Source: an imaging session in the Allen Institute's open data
# A change of scene can briefly wake the resting cells of mouse visual cortex

About 0.4 mm below the surface of one mouse's primary visual cortex, a small set of excitatory neurons works mainly while the animal sits still. Once it has been running for a while, they are close to silent. But when the screen switches to moving stripes or a film, many of them come on in the middle of the run, and the group stays active for about half a minute before dropping out again.

They are the most striking part of a wider surge. In this tissue the same gratings or footage typically draw two to three times as much activity at the start of a block as they do a few minutes later. What the cells signal about direction of motion stays largely steady. How strongly they respond, and how many take part, depends on how recently something changed.

## The tissue and the experiment

Layer 4 of the primary visual cortex receives the main input from the thalamus, which relays signals from the eye. Layer 5, just beneath it, sends output to other cortical areas and to the midbrain. This session sampled six planes from 338 to 418 µm deep, probably around the border between the two. Cell bodies in the lower three planes were about a third larger in cross-section, which fits that reading, but no marker confirms the layers.

The mouse, a 160-day-old male, carried the calcium indicator GCaMP6s in its excitatory neurons, so they brightened when they fired. Each plane was imaged six times a second for 59 minutes. Many neurons showed up in several planes, and 1,199 outlines reduced to about 697 distinct cells.

The mouse had no task. It watched blocks of drifting stripes (gratings), flashed dots, photographs, a two-minute film and plain grey. Gratings either filled the screen or were confined to a patch, and each lasted two seconds, with one second of grey between. The animal ran for 60% of the session, at a median of 39 cm/s, and took three rests of several minutes.

Activity is given here as percent change in brightness, after removing the glow of the surrounding axons and dendrites, the neuropil. Zero is the level in front of a grey screen, mostly during running. Averages over all cells are small, because few cells fire at once and the background at this depth is bright.

The ordinary visual properties were present. Against shuffled data, 38% of cells distinguished among full-screen gratings and 37% among patches, 84% followed the film repeatably, and 13% had a receptive field that the dots could map.

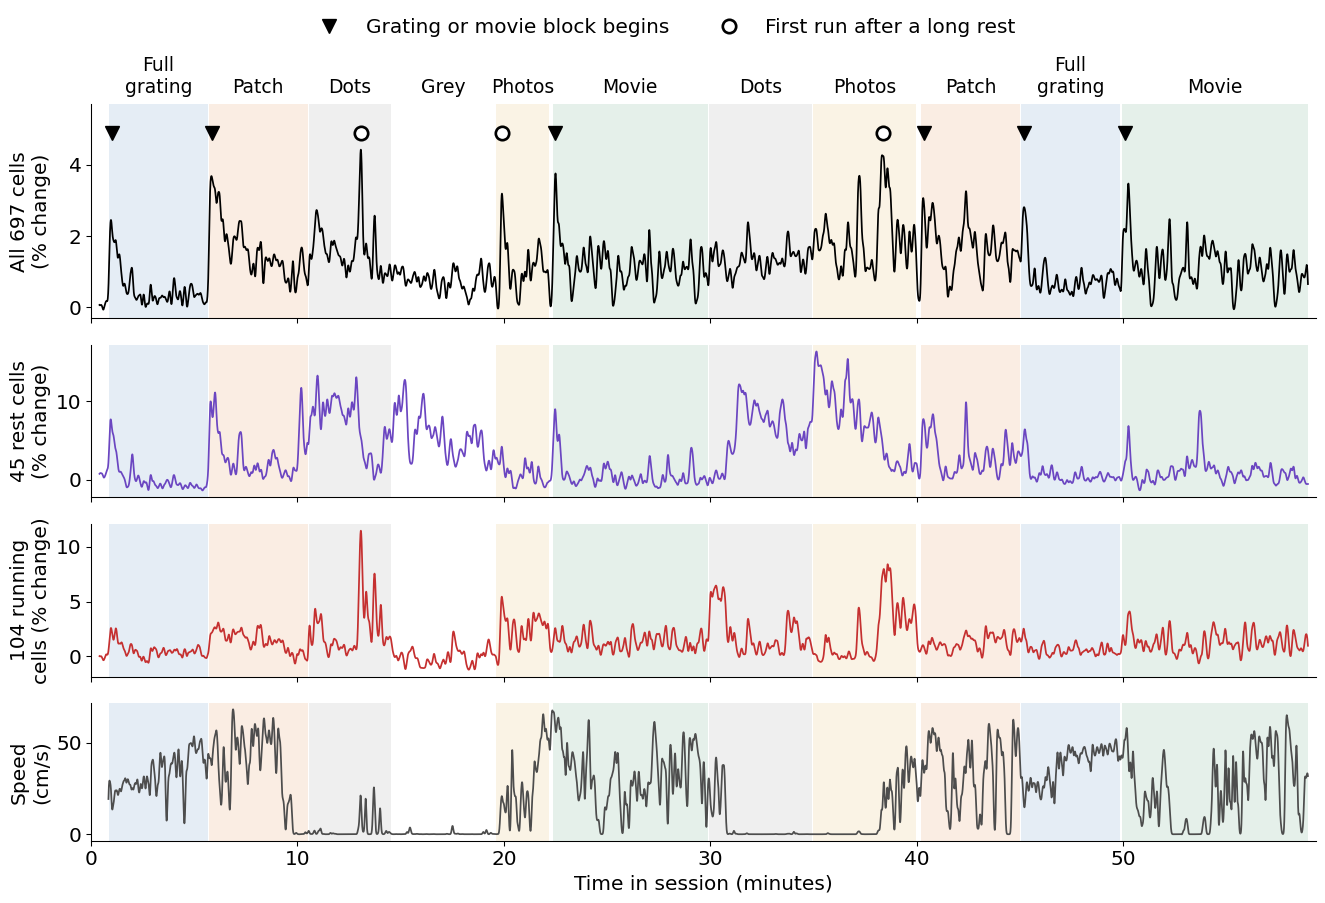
The whole hour is shown above. Most of the tall peaks in the top trace mark one of two events: a grating or film block begins, or the mouse starts to run after a long rest. The middle traces follow two groups of cells described below.

## Gratings and film open with a surge

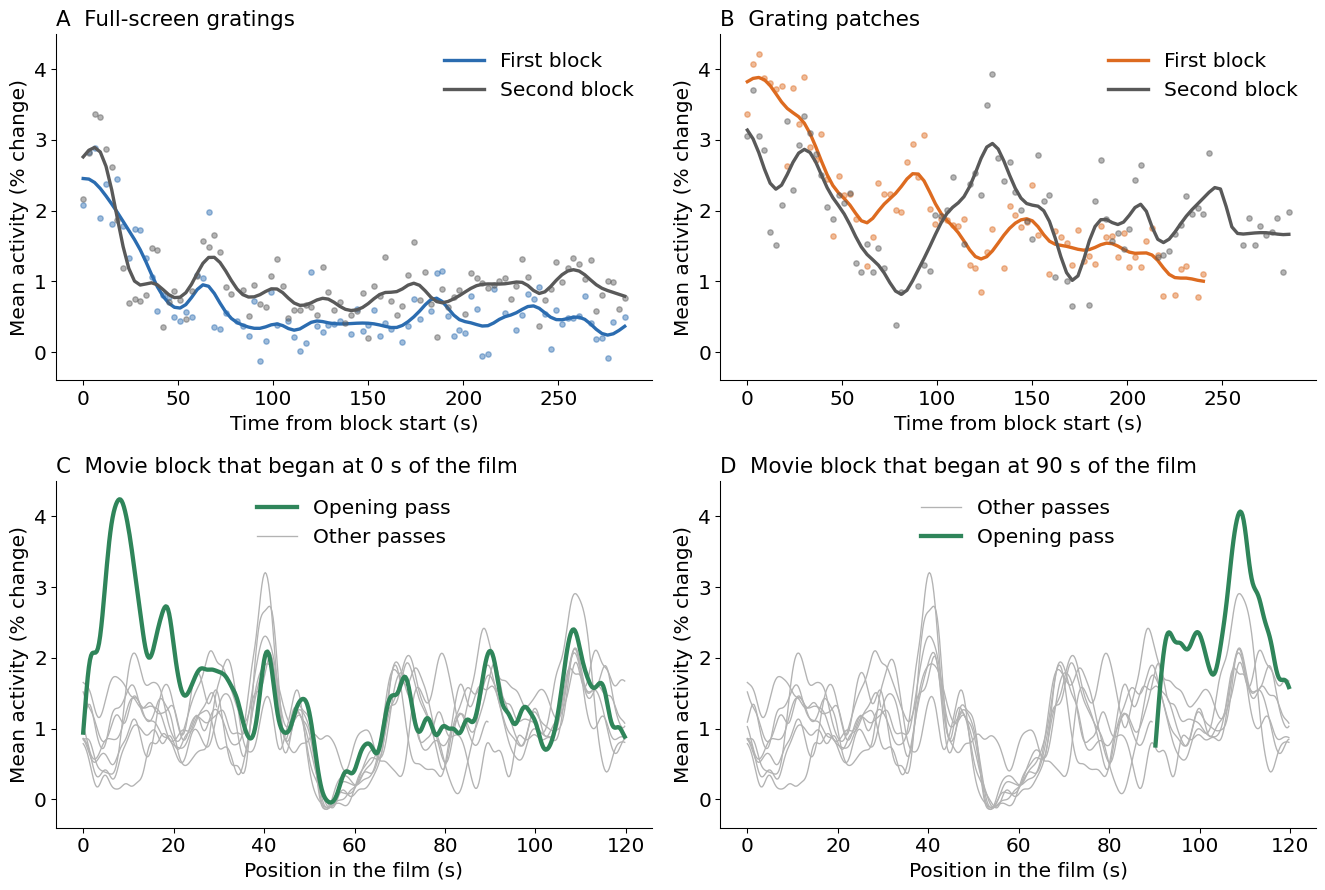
In the first 18 seconds of the four grating blocks, taken in order, mean activity while running was 5.1, 2.6, 1.4 and 3.4 times its level in the last two thirds of the block (panels A and B). The second patch block was the weak case, and its opening was no larger than some later swings. In the three clear cases the excess faded with time constants of 29, 67 and 18 seconds. With a lighter correction for neuropil, the ratios were 3.5, 2.3, 1.3 and 2.8, and the time constants at most 35 seconds. The largest ratios owe much to a late level close to zero. The rise within each trial was about twice as large early as late in all three clear cases.

The film gives the cleanest test, because its second block began 90 seconds into the footage. The surge moved with the start of the block (panels C and D). The opening 20 seconds drew 2.9 times as much activity as the same frames on other passes in the first block, and 1.9 times as much in the second. Each opening exceeded every other pass. The second surge came on footage that the mouse had already seen three times that hour, so the images need not be new.

Arousal, as far as pupil and wheel reveal it, does not account for this. Early and late in the grating blocks, pupil diameter differed by about 5% at most. The mouse ran only half as fast at the start of the full-screen blocks as later, and unusually fast at the film openings, but later stretches at similar speeds gave ordinary activity. Bleaching cannot explain an effect that returns in the fiftieth minute. A short break is not enough either. Fifteen blank trials left four-second gaps, and activity on the next grating was no higher than the block's usual level. Yet switching from full screen to patch, across a three-second gap, produced one of the largest surges.

Not every switch worked. The two photograph blocks and the first dot block began while the mouse was still, and the population as a whole showed little or no opening surge. The second dot block began during running and also showed little.

A likely mechanism is slow adaptation that is specific to the inputs in use. A new kind of stimulus would reach synapses and cells that have been idle, and these would then weaken or come under growing inhibition. In layer 2/3, Heintz and colleagues (2022, Nature Communications) found that parvalbumin interneurons drive a decline in some pyramidal cells' responses over several seconds. The decline here is slower and carries across gratings of different directions. A fading novelty signal from elsewhere in the brain, too subtle to show in the pupil, could also produce it.

## More cells join in, but preferences hold

The surge both strengthens active cells and adds new ones. On an opening full-screen trial, 11% of cells brightened by more than 10%, against 4% on a late trial. For patches the figures were 12% and 7%. Larger responses alone would carry more cells over that mark, so the better evidence for recruitment comes from cells that later fell quiet.

In the three clear surges, a little over half of the cells were all but silent late in the block, passing the mark on 1% of trials or fewer. At the opening they passed it on 5 to 6%. These recruits supplied 18 to 43% of the surge. The greater part came from cells that went on responding, more weakly, afterwards.

Well-tuned cells shown their favourite direction were at most 1.7 times as active early as late. In the three clear surges, the remaining cells were at least three times as active, from a much lower level. The population thus starts broad and narrows towards the cells best matched to the stimulus.

Those cells largely kept their preferences. Of 115 cells tuned in the first full-screen block, 57% preferred a direction within 30 degrees of the original some 44 minutes later, where chance gives 25%. Another 30% preferred roughly the opposite direction, as expected of cells that care mainly about the tilt of the stripes. For 125 patch-tuned cells, retested after 34 minutes, the figures were 69% and 18%.

The population pattern from one block identified which of 12 directions was on screen in 53 to 66% of trials in the matching block, against 8% by chance. It was right on 21 of the 32 earliest trials, so the surge did not obviously blur the message. A plausible reason is that a cell's wiring fixes its preference, while adaptation moves its distance from firing threshold. Weakly driven cells would then drop out first.

## Rest cells and running cells

During the dots and the longer photograph block, 45 cells (6%) were clearly more active when the mouse was still, and 104 (15%) when it ran. These are the two ends of a continuum, and the labels carried over only in part to other stimuli. In the patch and film blocks, where stops were short, about six in ten rest cells still favoured stillness, against 36% of all cells. Of the running cells, 82% still favoured running, against 64% of all cells. The two kinds were intermingled across the field.

Rest cells needed no pattern on the screen. During five minutes of grey, with the mouse still, they averaged 5 to 6%, while running cells sat near zero. They supplied a quarter to a half of the population's net activity, depending on the neuropil correction. Only 36% of them were tuned to gratings, compared with 62% of running cells. After the mouse stopped, they took roughly 20 to 50 seconds to reach full activity, as the pupil narrowed. That delay argues against a simple shift of focus when the wheel stops, as does the fact that cells seen in two planes favoured rest in both. It suggests that they follow a slowly changing brain state.

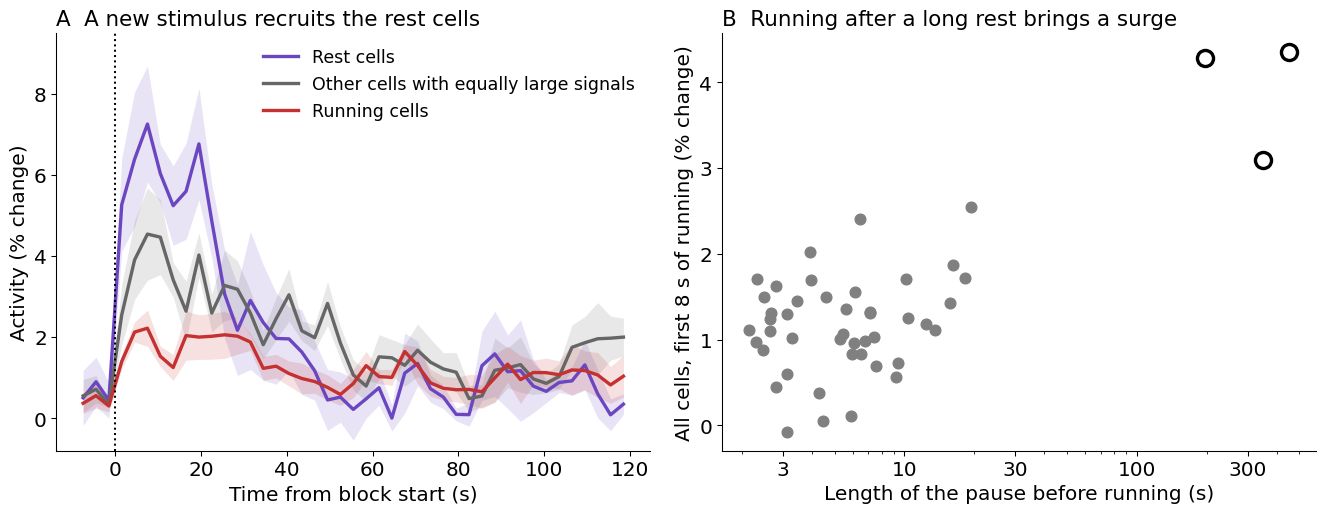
The surprise is that these cells respond so strongly to a change of stimulus during running (panel A; bands show the standard error across blocks). Over the six grating and film openings, none of which was used to pick them, rest cells averaged 6.0%, falling to 0.8% later in the block. Running cells went only from 1.8% to 1.1%. Averaged over the openings, 41 of the 45 rest cells showed some excess, as did two thirds of other cells. At any one opening, about four in ten rest cells gained more than three percentage points, twice the proportion among the others.

Cells with large signals show every effect more clearly, but that is only part of the explanation. Other cells with equally large signals went from 3.6% to 1.6%, a smaller excess (p about 0.01 across the six openings). The neuropil around the two groups surged equally.

Rest cells supplied 21% of the whole surge, or 14% with the lighter correction. That is two to three times their share by number, but most of the surge still came from other cells. They stood out little at the second film opening, and they did not respond when the dots began during running. When the second photograph block began, with the mouse still, their already high activity doubled to about 13%.

One guess is that these are easily excited neurons which steady running holds under inhibition. Pakan and colleagues (2016, eLife) showed that running during visual stimulation raises the activity of all three major classes of interneuron in layers 2/3 and 4. A fresh, strong input might outrun that inhibition for half a minute. No interneurons were recorded here, so the idea is untested.

## The first run after a long rest

A change in the animal could produce a surge as well (panel B above). Three times, the mouse began running after 3 to 7.5 minutes of rest. Mean activity over the next eight seconds was 4.3%, 3.1% and 4.4%. After 44 pauses shorter than 20 seconds it averaged 1.2% and never exceeded 2.5%. Short pauses within the same dot and photograph blocks gave 1.6%. Two slow walks after pauses of about 45 seconds, not plotted, gave about 2%.

Speed does not explain the difference, since the three long-delayed runs were slower, 17 against 31 cm/s. The pupil, however, widened by nearly 40% on those runs, against about 6% after short pauses. A bout of pupil dilation with barely any wheel movement, at minute 37, raised activity almost as much. A rise in arousal may therefore be the real trigger. Its effect did not last: after the third long rest, activity fell from 4.4% to 1.9% over a minute or so, while the mouse sped up and its pupil stayed wide.

The second of these runs came about 11 seconds into the first photograph block, so its surge may owe something to the new stimulus. The pictures alone did much less, though. While the mouse sat, the 63 cells that later responded most to the photographs reached only about 2%. When it set off, they rose to 12%. With the lighter correction the step was still about threefold.

Arousal may raise the effectiveness of visual input quickly, with adaptation then pulling activity back down. That would make the two kinds of surge related, but three events can only suggest it.

## Patch and full screen engage different cells

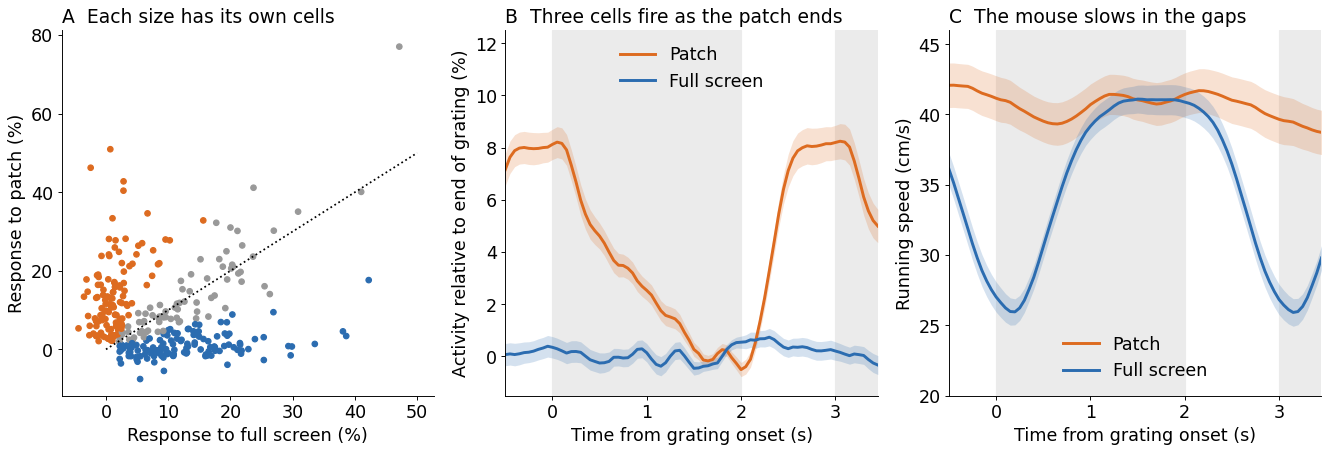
Once the surge had passed, a patch kept the population 2.6 times as active as a full-screen grating did, at matched running speed. Much of that was activity that persisted between trials, and the rise within each trial was only 1.3 times as large. A weaker response to a larger stimulus is the familiar surround suppression.

The average hides a roughly even split (panel A). Among 327 tuned, responsive cells, 38% responded at least twice as strongly to their best patch, and 39% at least twice as strongly to their best full-screen grating. The split was repeatable. The pattern of activity across cells correlated at 0.75 to 0.79 between same-size blocks more than half an hour apart. Between sizes it correlated at only 0.11 to 0.26, even for adjacent blocks.

The balance tipped with depth. From 338 to 370 µm, 44% of these cells favoured the patch and 33% the full screen. From 386 to 418 µm, the figures were 25% and 51%. The trend survived allowance for position and signal quality, but could not be separated from the growth in cell size. It would fit a passage from locally driven layer 4 cells to layer 5 cells that pool over more of the scene.

Somatostatin interneurons are thought to supply much of surround suppression. Running is known to weaken the suppression (Ayaz and colleagues, 2013, Current Biology), yet here many cells showed it strongly even at 40 cm/s. Some apparent preference for the full screen, however, may just mean that the patch missed a cell's receptive field. Size preference also varied across the imaged field, and activity in the second patch block varied with eye position (correlation 0.4 to 0.5).

## What happens when a grating ends

Most cells simply faded when a grating went off. Thirteen brightened reliably after the patch in both blocks, and four after the full screen. These counts depend on the neuropil correction, so the best evidence comes from the few cells whose uncorrected brightness also rose on average. Three of them gained 7 to 9% within a second of the patch vanishing, after most directions of motion, and less than 1% after a full-screen grating (panel B; shading marks the grating). A fourth dimmed under gratings of either size and recovered by 7 to 10% in the gaps.

Release from inhibition is the simplest account. The patch would suppress the three cells and then let them rebound, whereas a full-screen grating may hold them down through the one-second gap.

Two other cells were remarkable for what they ignored. One averaged 33% through the photograph blocks yet sat below its grey-screen level during the film, although both show natural scenes. It may need abrupt changes of the whole image. Another held 13 to 14% through both dot blocks and never averaged above 2.3% in any other block, perhaps because it has a very strong suppressive surround.

The mouse itself followed the rhythm of the full-screen gratings (panel C). It ran at 41 cm/s while the stripes were on and dropped to 27 cm/s around the end of each grey gap. The slowing appeared on 86% of 182 running trials. With patches, speed stayed near 41 cm/s throughout. On the eight occasions when a blank trial lengthened a full-screen gap, the mouse ran in fits and starts, averaging 30 cm/s until the stripes returned. Wide-field motion thus seems to have sustained its pace in these blocks, though this recording cannot say whether the cortex is involved. It does mean that responses to the two sizes came with different rhythms of movement.

## What this session adds

In this one mouse, cells probably near the border of layers 4 and 5 largely held their preferences for direction and size over most of an hour, while the level and spread of activity shifted over tens of seconds. After minutes of running in front of the same kind of grating, the response was left mostly to a small, well-tuned subset. A switch to gratings or film briefly strengthened responses and brought in more cells, with the cells of quiet rest prominent among them. Whether downstream areas read that surge as a signal that the scene has changed remains a guess.

